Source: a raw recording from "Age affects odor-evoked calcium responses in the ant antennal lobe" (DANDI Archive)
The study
The authors image the antennal lobe of living clonal raider ants (Ooceraea biroi) during odour delivery, and ask whether odour coding differs between young, nurse-like ants (about two weeks old) and older, forager-like ants (about two months old). Ants received five general odorants, two alarm pheromones or paraffin oil solvent, with odours at 3% or 48%.

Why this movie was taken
It is one recording of that collection, not chosen for what it shows and possibly uneventful: a 15-day-old worker given 3% 4-methyl-3-heptanone (alarm pheromone), triggered from 2.4 to 7.4 s. GCaMP6s in Orco-positive olfactory sensory neurons reports calcium in their axons in the glomeruli. Right antennal lobe; up is lateral, right is anterior. Two-photon imaging, 40 volumes 1.21 s apart, 0 to 47.18 s; 0.385 µm per pixel. Top row: mean of 4 planes 25-70 µm deep; bottom row: 85-130 µm; glomeruli outside these planes are missed. Left: fluorescence, with separate contrast for each row. Right: dF/F against the first 3 volumes (dark grey none, brighter a rise, black a fall). Planes are aligned in x and y only: depth shifts can cause flicker or lobe-wide mottling, and bleaching slow dimming.

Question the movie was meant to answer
Does calcium in the glomeruli change around the odour, and if so where, when and for how long?

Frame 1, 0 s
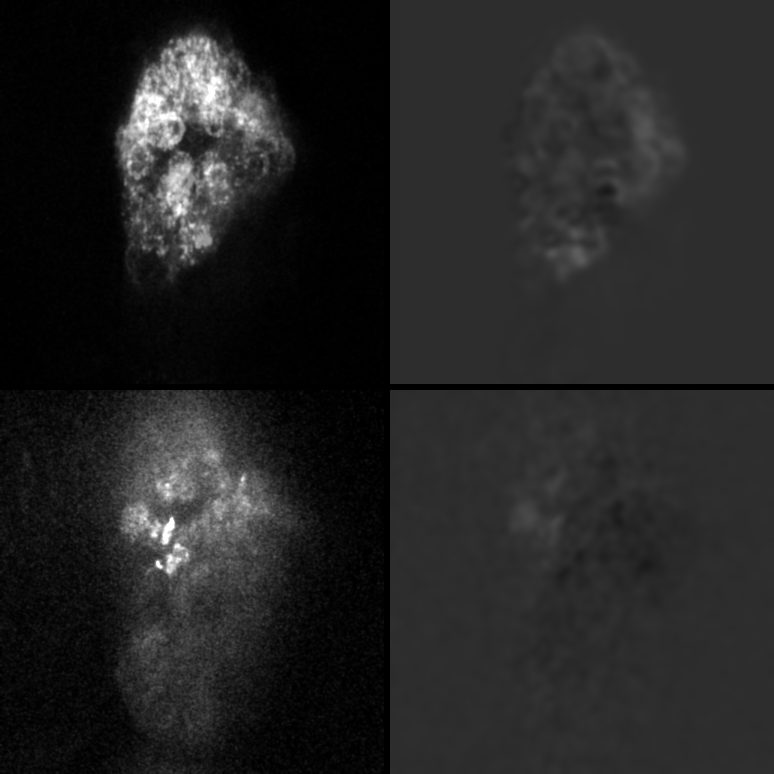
The antennal lobe is the ant's first olfactory relay, where axons of sensory neurons from the antenna end in glomeruli, each generally collecting neurons that express the same odorant receptor. Odorants open channels formed by a receptor and Orco; the neurons depolarise, spikes reach the axon terminals, and calcium enters and drives transmitter release onto projection and local neurons. GCaMP6s reports that presynaptic calcium, so this is the lobe's sensory input rather than its output. Clonal raider ants have about 500 glomeruli, and in earlier work alarm pheromones activated only a few. The antenna does detect 4-methyl-3-heptanone, which alone repels these ants [PMC9941220]. The test here is whether a low dose recruits such a sparse set in a young worker.

The lobe is now unstimulated, more than 2 s before the odour trigger. Resting GCaMP6s outlines tightly packed glomeruli in the shallower planes, several as rings with dimmer centres, probably because the sensory axons terminate mostly in the outer shell. Deeper, glomeruli are fainter through scattering tissue, and the intense clumps near the centre may be axon bundles or strongly labelled terminals. The faint rises at the anterior and medial margins, and on the posterior side deeper down, cannot be responses to the odour. Because this volume is itself part of the baseline, they mean only that these areas are brighter than their own early average; spontaneous activity or slight depth movement could explain them.

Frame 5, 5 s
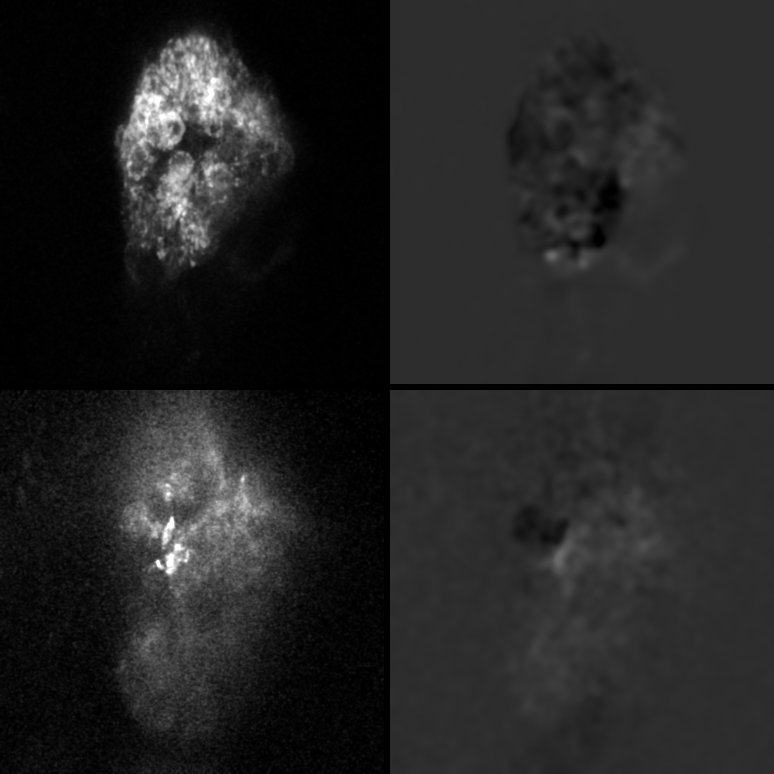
The lobe has had about 2.4 s since the odour trigger, and no glomerulus yet shows a convincing calcium response. The earliest rise after the trigger is in the medial of the two bright deep clumps, about 15% at 4 s and 30% at 5 s. It could be sensory axons starting to fire, but the glomerular cluster just posterior dims at the same time, as expected if bright tissue slides through the focal planes.

The shallower lobe also seems to be moving in depth. Neighbouring patches rise and fall together, the bright glomerulus near the medial tip loses its outline, a patch on the anterior-medial side darkens strongly, and a faint bent contour appears beyond that edge, where there was almost no signal. Odour-evoked inhibition could lower axonal calcium, but it would not redraw glomerular outlines.

This instability did not wait for the pheromone. The shallow anterior margin had already gone from about 19% above to 19% below its early average by 2.4 s, and the posterior deep cluster was falling too. The ant was therefore probably moving its brain spontaneously; an added reaction to the pheromone is possible but not shown. A whole glomerulus brightening in place would be better evidence of a response.

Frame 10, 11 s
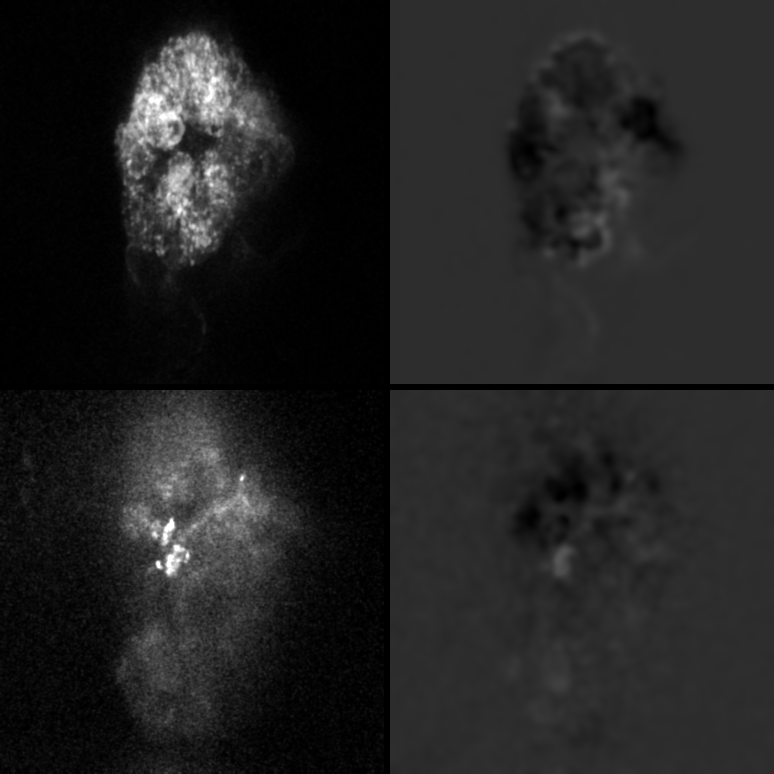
The sensory axons show their best-timed candidate response in a small group of glomeruli in the deeper medial lobe. One compact glomerulus-like patch rises by about 13% at 7 s and 29% at 8 s, then falls to 13% at 10 s and 9% at 11 s. Several spots around it light up and sharpen only at 8 s, so part of that peak is probably tissue passing through focus. The central patch, however, is up before and after that single volume, as a brief presynaptic calcium rise outlasting the odour through slow GCaMP6s decay would be.

Two other places also rise during the odour. The medial bright clump stays about 20 to 40% up, but it is very bright and sharply bounded, so a small depth change would alter it greatly. In the shallower lobe, glomeruli on the anterior-medial side and near the medial tip go from well below their starting signal at 5 s to about 35 to 50% above it at 8 s, then fade by about half or more by 11 s. That time course suits an odour response. Yet the rises form crescents and rings that shift between volumes, a curved fibre-like contour shows beyond the medial tip at 6 s and again at 10 to 11 s, and the anterior margin darkens abruptly at 11 s. Movement clearly contributes, so none of the three is secure.

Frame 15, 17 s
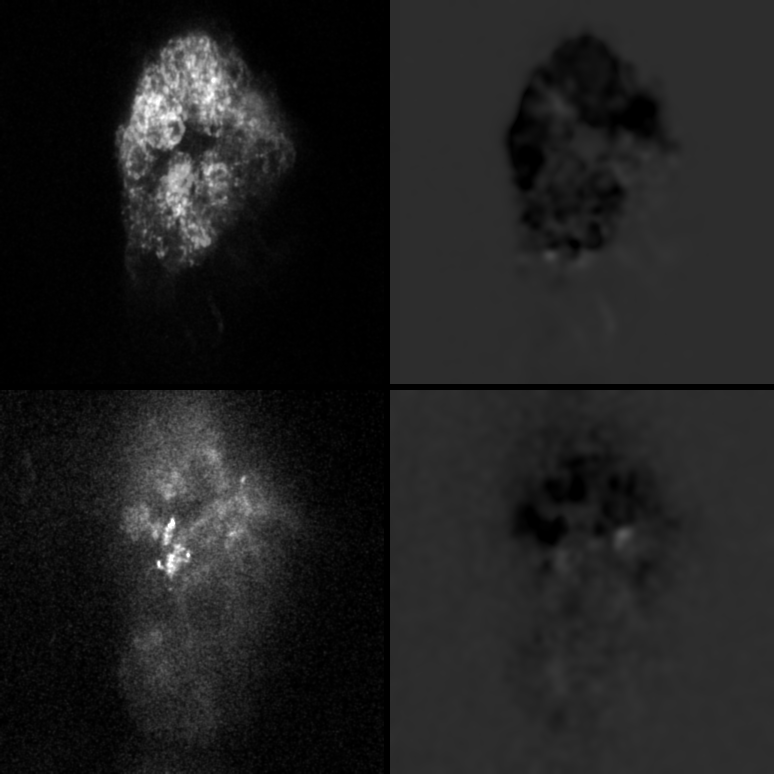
The sensory axons show no new calcium response that can be tied to the pheromone, which ended about 4 to 10 s earlier. The candidate glomeruli in the deeper medial lobe stay close to their starting signal, so their rise near 8 s has not been sustained or repeated. The medial bright clump, about 30% up at 12 s, drops below baseline at 14 to 15 s, is about 20% up again at 16 s and nearly back by 17 s. GCaMP6s in firing axons should fade more smoothly, so this flicker weakens its claim to be an odour response.

In the shallower lobe, the anterior-medial side brightens at 12 s, shrinks to a thin rim at the medial tip by 15 s, and is lost at 16 s as most of the lobe darkens. The fibre-like contour beyond that tip also disappears, then returns at 17 s slightly more anterior, so the tissue is still moving. Movement plus bleaching probably explains the broad loss; reduced spontaneous firing after the odour is possible, but a sparse odour code would not predict it across so many glomeruli.

Deeper down, one compact spot anterior to the bright clumps rises at 16 s and weakens by 17 s. Spontaneous activity or a glomerulus entering focus is likelier than a response this late.

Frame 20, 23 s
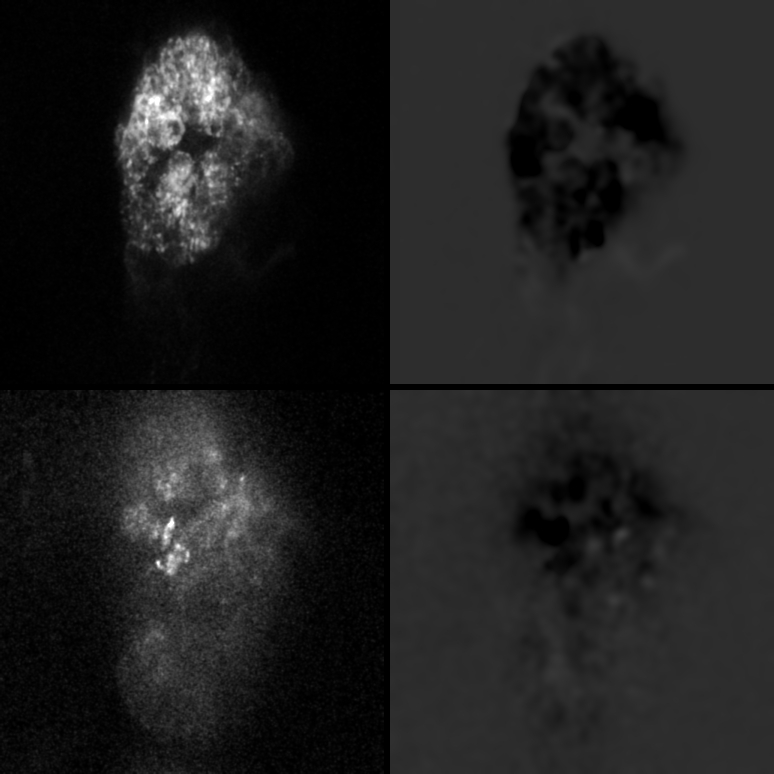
The sensory axons remain without a response attributable to the pheromone, now 10 to 16 s after it ended, and most glomeruli sit below their starting signal. In the shallower lobe the loss deepens medially, where a ring-like glomerulus on the anterior side loses its outline. Bleaching could contribute to the persistent dimming, but a blurred outline points to tissue leaving the imaged depth rather than to inhibition of axonal calcium.

Deeper down, a group of anterior glomeruli brightens together at 22 s and falls back by 23 s. A spontaneous burst is possible, but GCaMP6s signals usually decay more gradually, so a brief depth shift is likelier. A faint bent contour also appears beyond the anterior-medial margin at 23 s, supporting continued movement.

The compact deep spot stays above baseline until 22 s and is only faintly so by 23 s. A bright structure that has shifted into focus explains this better than late odour-evoked firing. The medial bright clump meanwhile sinks well below its starting signal, as its posterior neighbour did earlier, as if both were leaving the imaged depth.

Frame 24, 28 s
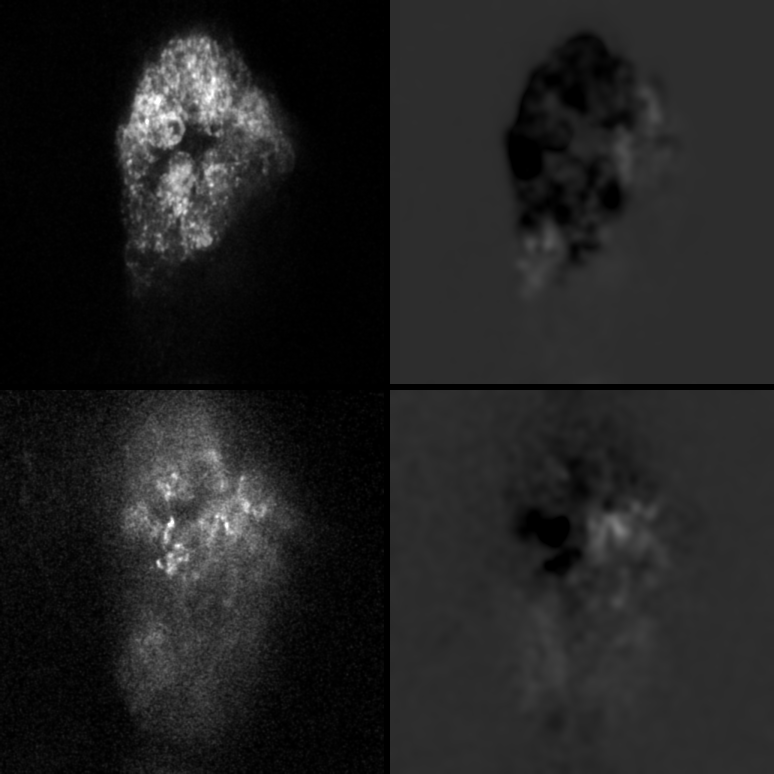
The sensory axons show their strongest deep rise since the odour window, but it begins about 18 s after the pheromone ended, too late for a direct response. Anterior to the bright clumps, a deep group brightens from 25 s, strengthens by 27 s and spreads anteriorly by 28 s. A spontaneous burst could last this long, but new fine, bright strands and puncta appear there, so axons coming into focus are likelier than calcium rising in glomeruli already in view.

The shallower lobe also points to movement. Glomerular tissue extends beyond the posterior-medial edge at 27 to 28 s, and the anterior margin goes from well below its starting signal to above it in one volume, while the posterior margin stays dark. Such uneven change probably means the lobe is tilting or deforming. Bleached GCaMP6s would not recover so abruptly, so bleaching was not the main cause of the earlier anterior loss.

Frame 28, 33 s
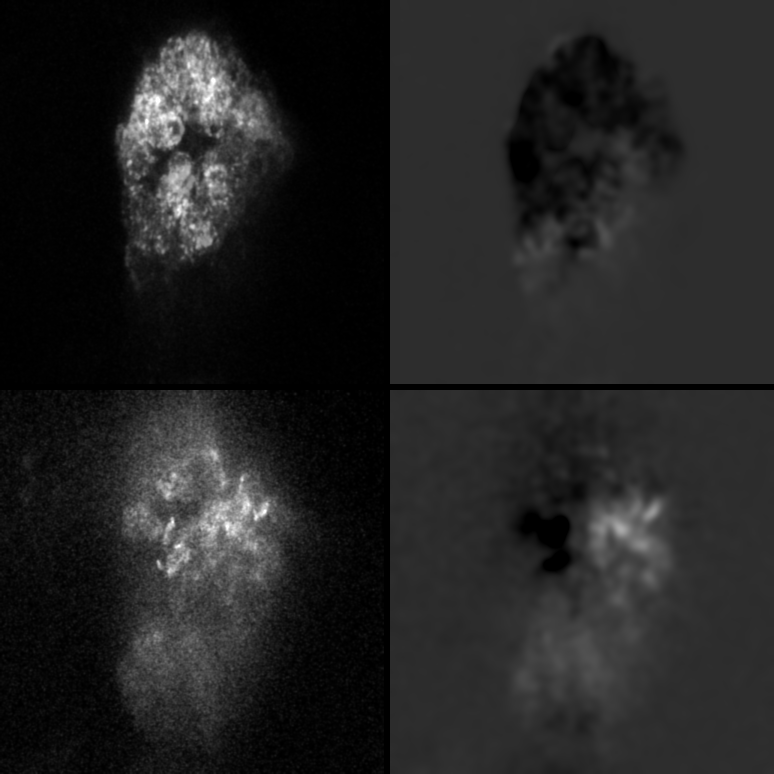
The sensory axons still give no activity pattern that points to the pheromone, now 21 to 25 s after it ended. The deep anterior rise has lasted too long for a brief spontaneous burst: its core stays about 45 to 60% up throughout, and the rise is broadest at 33 s, when a fine strand at its anterior-lateral edge sharpens and brightens. Meanwhile the bright clumps just posterior stay well below their starting signal. Axons settling into the imaged depth as their neighbours leave it explains this pairing best, though prolonged firing in some axons is not excluded.

The shallow anterior margin is bright at 28 and 30 s, dark at 29 and 31 s, then partly recovered at 33 s. GCaMP6s can hardly follow such large alternating swings, so the brain is probably being moved repeatedly, perhaps by muscle contraction or haemolymph pumping.

The deep medial lobe brightens diffusely from 29 s, by about 10 to 16% by 33 s. This shows that movement alone can raise signal where the 8 s candidate lay, although the new rise is broad and lacks that candidate's compact outline and quick decline.

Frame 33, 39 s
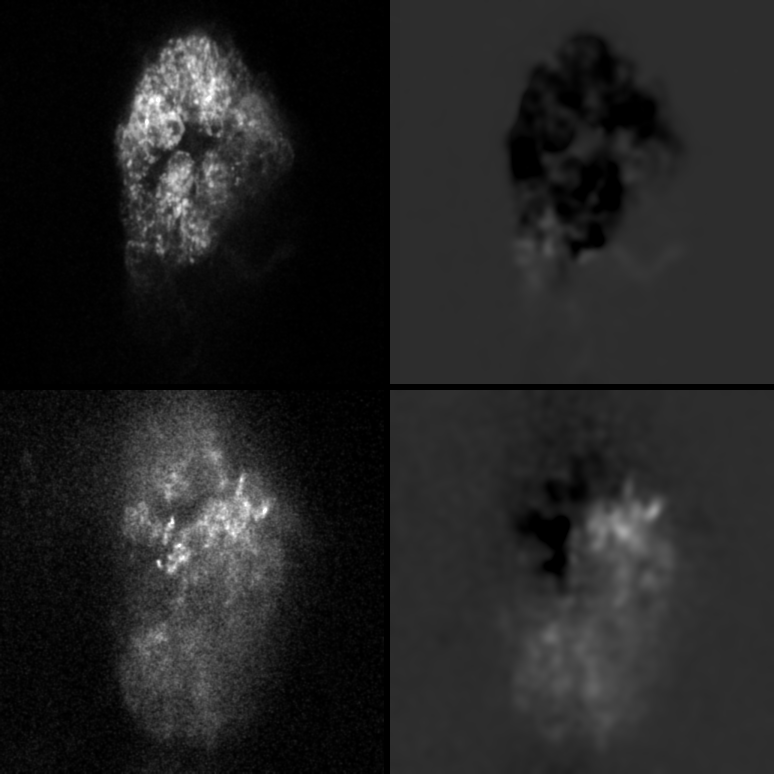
The antennal lobe is still shifting in and out of the imaged depths, and no glomerulus shows a calcium rise that can be linked to the pheromone, now 27 to 32 s after it ended. When the shallow anterior margin darkens strongly, at 36 and 39 s, the bent contour reappears beyond the anterior-medial edge. At 38 s the margin partly recovers and the contour vanishes, while a ring of puncta lateral to the deep bright clumps brightens and the anterior strand peaks. By 39 s the ring is back below its starting signal. Sensory axons firing together could light up a ring, but GCaMP6s would probably leave a decaying tail, and the simultaneous shallow changes favour the whole lobe shifting in depth.

Beneath these jumps lies a slower change: the deep anterior axons stay bright, the clumps behind them stay low, and the diffuse medial rise persists. Lasting displacement or deformation of the lobe probably explains this better than half a minute of delayed sensory firing.

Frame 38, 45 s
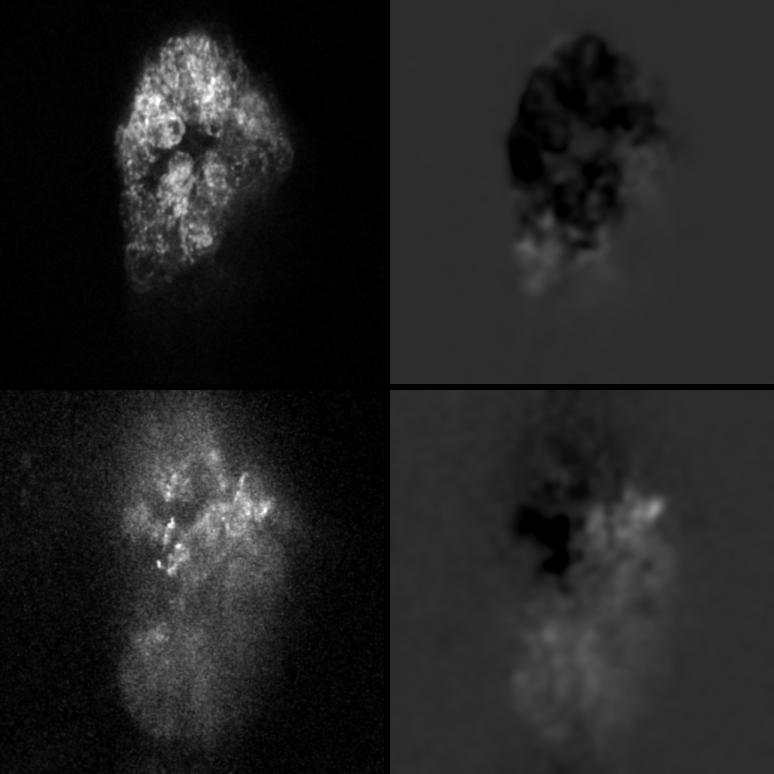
The sensory axons end this interval, about 38 s after the pheromone, without a calcium response that can be tied to it. The deep anterior group peaks at 41 s and again at 44 s, then loses much of its rise by 45 s. That last drop could be spontaneous firing ending, but GCaMP6s usually decays more slowly, and in the same volume ring-like glomeruli sharpen at the shallow posterior-medial edge and anterior tip. Tissue moving through the imaged depths explains both.

The lobe does not simply switch between two positions: the shallow anterior margin recovers at 41 s and partly at 45 s, yet the deep group is bright at the first and dim at the second. The contour beyond the lobe also returns at 42 s only as a short anterior segment. The lobe probably tilts or deforms as well as shifting.

The deep clumps stay low throughout. Nothing here adds to the rises seen during and just after the odour, and a sparse response hidden by movement or outside these planes cannot be excluded.

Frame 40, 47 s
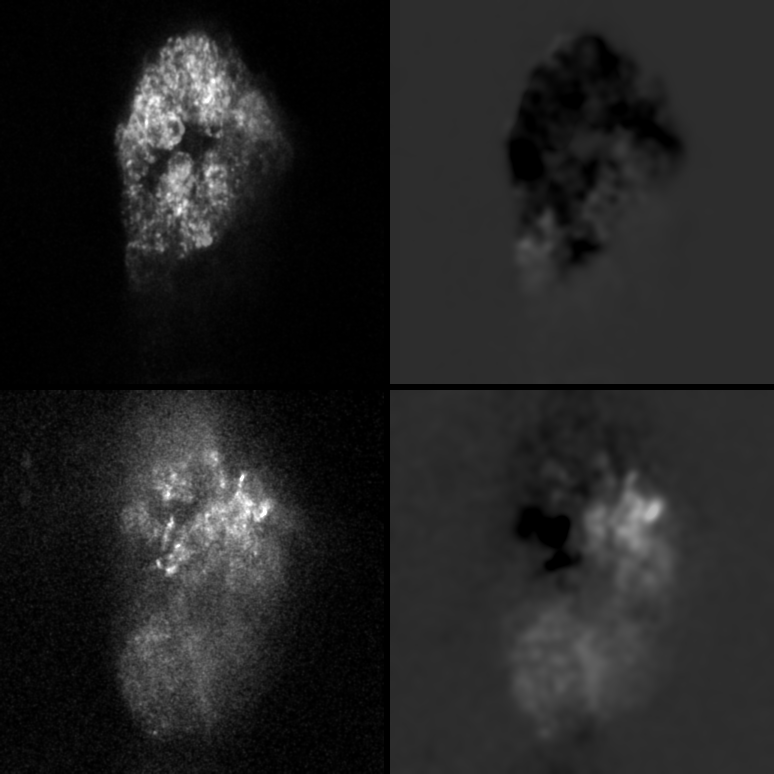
The recording ends with the antennal lobe still moving and no sustained, glomerulus-shaped calcium response to the pheromone. At 46 s the shallow anterior margin darkens and a faint streak appears beyond the medial tip, while the deep anterior axons stay as dim as at 45 s. By 47 s those axons brighten again along with fine strands, the puncta lateral to the clumps and much of the deep medial lobe, as shallow medial ring outlines fade. Spontaneous firing could brighten some axons, but a rise this broad, about 40 s after the odour and coupled to lost outlines, fits tissue changing depth. The margin is dark whether the deep group is dim or bright, which supports tilt or deformation over a simple two-position shift.

The compact deep medial rise at 7 to 11 s therefore remains the best-shaped candidate, with the shallow anterior-medial rise of the same seconds a less certain one. Such motion could create or mask a sparse response to this low dose; repeats and solvent trials would be needed to tell a weak response from none.

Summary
In the antennal lobe, axons of olfactory sensory neurons end in glomeruli. Odorants acting on receptor-Orco channels make these neurons fire, and GCaMP6s reports the calcium that enters their terminals. At 0 s several glomeruli were outlined as rings, and the lobe was already unsteady before the odour trigger (2.4 s). Three places rose around the odour: a medial bright clump from 4 s (flickering until about 16 s), glomeruli on the shallow anterior-medial side and tip from 6-7 s (about 35-50% near 8 s, gone by 15-16 s), and a compact deep medial patch (13% at 7 s, 29% at 8 s, 9% at 11 s). All three changed amid signs of tissue moving through focus. Nearly all of the shallow lobe then fell below its starting signal (from 16 s), while the anterior margin swung between dark and bright, faster than GCaMP6s should allow. From 25 s deep anterior axons brightened, dropped at 45-46 s and recovered at 47 s. The deep medial lobe rose diffusely from 29 s, while the central clumps stayed low. A lobe that shifts, tilts or deforms in depth, with some bleaching, explains the late changes best.

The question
This movie answers only partly: calcium may rise briefly in a few glomeruli around the odour, but movement prevents certainty. The best-shaped candidate is the deep medial patch, up from 7 to 11 s in one place, although its neighbours' flash at 8 s shows that focus changed too. The shallow anterior-medial rise has a suitable time course but shifting outlines, and the medial clump flickers too abruptly. In another young ant given the same dose, one deep medial glomerulus rose by nearly 60% by about 12 s and took more than 10 s to fade, so this dose can evoke a clear response; the patch here is weaker and shorter. In this ant's ethanol trial no comparable sustained deep rise appeared in the lobe. The 11 s and 39 s frames show the anterior margin dark while contours appear outside the lobe, pointing to movement. The 28, 39 and 47 s frames show strong deep rises, too late for a direct response. A sparse response hidden by movement, or outside these planes, remains possible.

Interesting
1. Several shallow glomeruli are rings with dim centres (0 s), while neighbours look filled. Sensory axons may terminate mainly in the shell of some glomeruli, leaving the core to other neurons. The rings are clear, but their meaning is moderately uncertain because the plane of section matters. Synaptic and projection-neuron labelling in fixed, fully reconstructed lobes would test it.

2. The lobe was moving before the trigger and kept moving to the end, and the same ant's ethanol trial also shows shifting patches. Spontaneous head, antennal or gut movement is therefore likelier than a specific reaction to the alarm pheromone, although the pheromone could have added to it. Filming the ant during repeated pheromone, solvent and no-odour trials, with a calcium-independent marker, would separate these.

3. The central deep clumps dimmed lastingly, the posterior part first and the medial clump by about 20 s, before fine anterior axons brightened from 25 s. Slow tilt or swelling is likely; falling calcium in initially overloaded or damaged axons is a weaker guess. Three-dimensional registration with that marker would show whether the clumps moved or their calcium fell.

